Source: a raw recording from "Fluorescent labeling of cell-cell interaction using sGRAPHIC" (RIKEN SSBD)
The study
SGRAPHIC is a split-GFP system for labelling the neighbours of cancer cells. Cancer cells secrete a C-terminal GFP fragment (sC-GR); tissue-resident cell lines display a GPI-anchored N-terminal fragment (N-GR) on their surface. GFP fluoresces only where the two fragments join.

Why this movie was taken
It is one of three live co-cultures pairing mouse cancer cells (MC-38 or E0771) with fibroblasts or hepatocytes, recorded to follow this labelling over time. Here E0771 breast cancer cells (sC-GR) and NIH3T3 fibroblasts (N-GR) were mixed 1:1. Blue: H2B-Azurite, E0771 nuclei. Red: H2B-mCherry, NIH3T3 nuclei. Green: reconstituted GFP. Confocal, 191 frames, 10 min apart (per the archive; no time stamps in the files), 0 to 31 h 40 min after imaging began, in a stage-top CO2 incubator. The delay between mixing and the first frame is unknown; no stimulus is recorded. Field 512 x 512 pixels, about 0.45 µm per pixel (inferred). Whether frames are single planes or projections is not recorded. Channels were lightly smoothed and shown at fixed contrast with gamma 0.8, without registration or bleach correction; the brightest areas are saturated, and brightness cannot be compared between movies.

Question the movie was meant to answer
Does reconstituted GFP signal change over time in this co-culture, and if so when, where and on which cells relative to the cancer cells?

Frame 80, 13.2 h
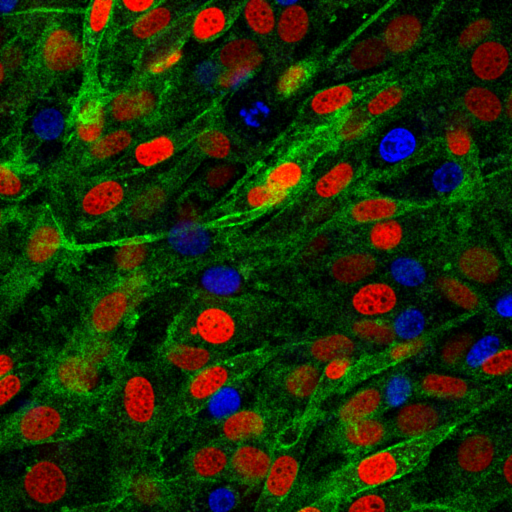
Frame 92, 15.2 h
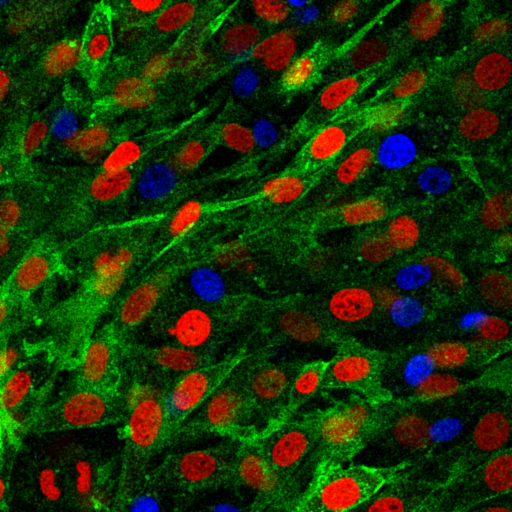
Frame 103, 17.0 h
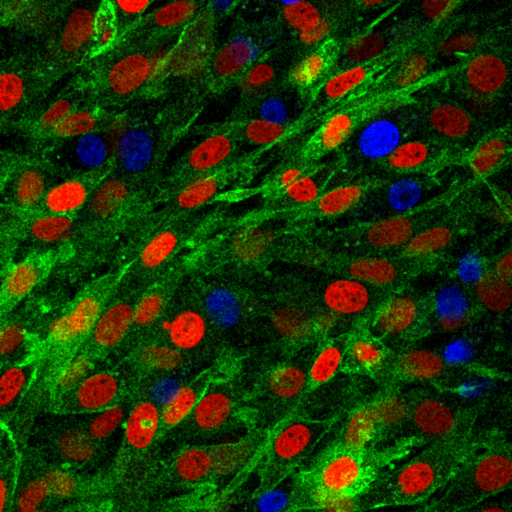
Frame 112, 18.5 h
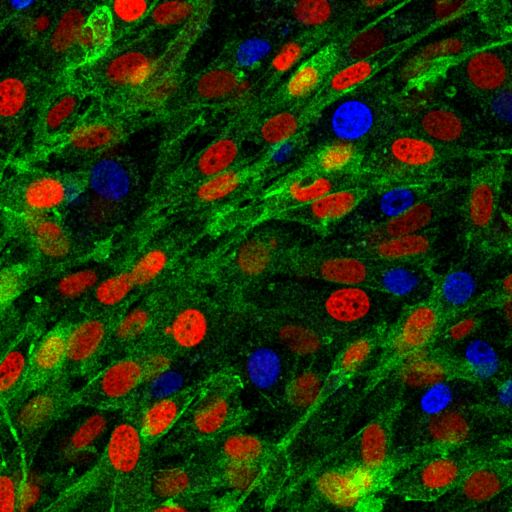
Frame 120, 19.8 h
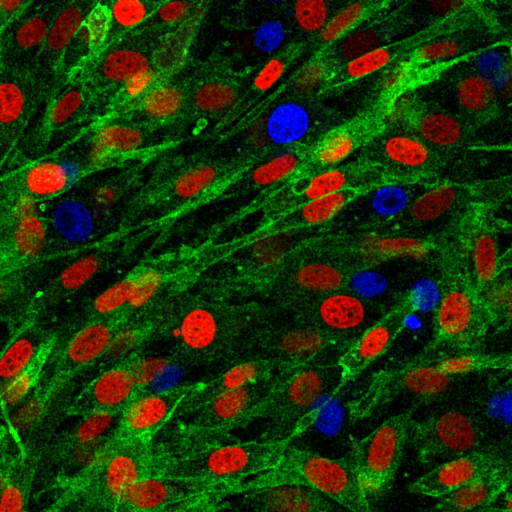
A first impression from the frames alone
An early cancer-cell division is quick, whereas several later ones stall, missegregate or lose their chromatin from view. Seen: an E0771 cell rounded by 12.7 h reaches anaphase by 13.8 h. Later, one takes from about 24.8 h (clumped) to 27.3 h to separate its chromatin, and three others (condensing at about 22.8, 24.0 and 27.7 h) fade without visible daughters. A fibroblast at 30.3-31.2 h still goes from ring to anaphase in about an hour. Inference: a mitotic problem that grows with time and mainly affects E0771. Possible causes are light damage from repeated violet excitation of H2B-Azurite, crowding that blocks rounding, or intrinsic instability. The sample is very small and focus can hide daughters.

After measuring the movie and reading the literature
Four cancer cells stall while nearby fibroblasts divide
In one field of one movie, four of five breast cancer cells that began dividing after about 22 hours still held undivided, condensed chromosomes 90 minutes or more later, whereas six fibroblasts in the same field were scored as separating theirs in 40-60 minutes.

Two parts of the first reader's claim cannot be upheld: growth with time rests on one early division (p=0.17), and no cause can be tested here.

What survives is a contrast in one field. The early E0771 cell separates its chromosomes 50 min after condensing. Of five scored late E0771 mitoses, four show no anaphase for at least 90 min. One of them divides at about 140-150 min with fragments between the masses; the other three leave view undivided. The fifth is lost after 50 min and says nothing. Two edge cells were not scored; both end as two nuclei, and on the most hostile reading were not slow, making it four of seven.

Six fibroblasts in the field were scored at 40-60 min and six MC-38 cells in the sister movie at 40-70 min, none reaching 90. Late E0771 differs from both (p=0.005 and 0.002; p=0.012 and 0.015 if vanished cells divide at once). Several things weaken this. Few controls overlap the late window: two fibroblasts and one MC-38 cell, with another just before. One of those fibroblasts shows its second daughter late, so could be read as up to 90 min. An MC-38 division also has a stray fragment, and MC-38 daughters also fade. Scoring was unblinded.

The frames are, by the paper's Methods, maximum projections of limited stacks. Projection could hide an anaphase along the viewing axis and falsely prolong A or E, whose chromosomes form compact masses; C's and D's edge-on plates are not open to that. Limited depth probably explains the vanishing of D, E and F.

Cause is inference. I favour imaging stress on susceptible cells (about 40%), because light is known to prolong mitosis; PMC10620154 is the nearest paper opened. MC-38 with the same label argues against light alone. Ploidy does not fit D and E, and crowding does not fit neighbours that divide.

Cell A is the oddest. Its chromosomes drift to one end and leave view; a body with almost no visible chromatin persists for 6.7 h, later joined by a thread to a nucleus. It keeps its diffuse histone signal, whereas that around C's chromatin fell after anaphase; but in B it hardly changed, so the control is weak. The partner nucleus was not measured. This is one cell with its decisive step hidden.

New here is only the unequal timing in this dataset, and that one cell. A second E0771 field, recorded doses and z-stacks would decide.

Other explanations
1. Intrinsic instability or high ploidy of these cells, about 25%. For: A and C have large premitotic nuclei (1,580 and 1,555 px; fast B 1,206). Against: slow D and E are 1,071-1,137 px, and MC-38 nuclei of 1,091-2,186 px include prompt dividers. Test needed: unimaged E0771, karyotype.
2. Crowding blocks rounding, about 20%. For: confinement prolongs mitosis; A elongates at f147-161. Against: A, C and E lie in rounded dark gaps while stalled; red nuclear counts are flat, 58-70; NIH3T3 beside them divide. Test needed: density series.
3. Bright Azurite as photosensitiser (part of the leading idea). For: A and C are brightest. Against: D and E are intermediate; saturated MC-38 M1 took 60 min, though brightness is not comparable between movies.
4. Chance, scoring or projection, about 15%. For: one field, five cells, unblinded; A and E are compact masses in which an anaphase along the viewing axis could be hidden; R6 shows such a late-appearing daughter. Against: C's and D's plates are seen edge-on, so their delay is not explained this way; p stays at or below 0.016 in the sensitivity runs, none of which models early hidden anaphase in A and E.

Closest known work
Nearest opened: PMC10620154 (passages). Same: fluorescence illumination of H2B-labelled cells prolongs mitosis. Differs: dose was varied, human RPE1 and BJ-5ta. Left as new: only the unequal timing between E0771 and the other two cell types in this dataset, and the one odd cell A.
PMC12738901 (opened, passages): near-UV from 0.6 J/cm2 delays CHO mitosis; unsynchronised cells about 30 to over 55 min at 60 J/cm2. Differs: measured dose, no co-culture.
PMC7423972 (opened, passages): review; confinement prolongs mitosis and causes multipolar division. Differs: imposed confinement.
PMC4696517 (opened, passages): confined MDCK cells escape and then divide unperturbed. Differs: no delay after escape.
Not opened, titles and abstracts only: PMC8718804 (mitotic delay not a sensitive readout of blue light in PC3), PMC2851613 and PMC11529606, PMC6715697 and PMC4443816.
Three searches returned no match for a chromatin-poor body after a stalled cancer-cell mitosis; that is not proof of absence.

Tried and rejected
Whole-field focus loss: rejected, neighbours stay sharp. Time trend within E0771: untestable, one early cell (p=0.17). Nuclear size or Azurite brightness as sole cause: D, E and MC-38 do not fit. Perichromatin ring: failed for most frames of E, and barely changed in B. Partner nucleus of A: on rechecking positions, the objects listed at f174-179 in a check match a neighbouring nucleus, and later ones merge with other objects, so they are not used as measurements of the partner. E0771 mitoses were searched at every 2-4 frames over much of f1-133, so a brief one could be missed. Not run: blind rescoring, integrated DNA signal of A's partner, z-stacks (not in the files).

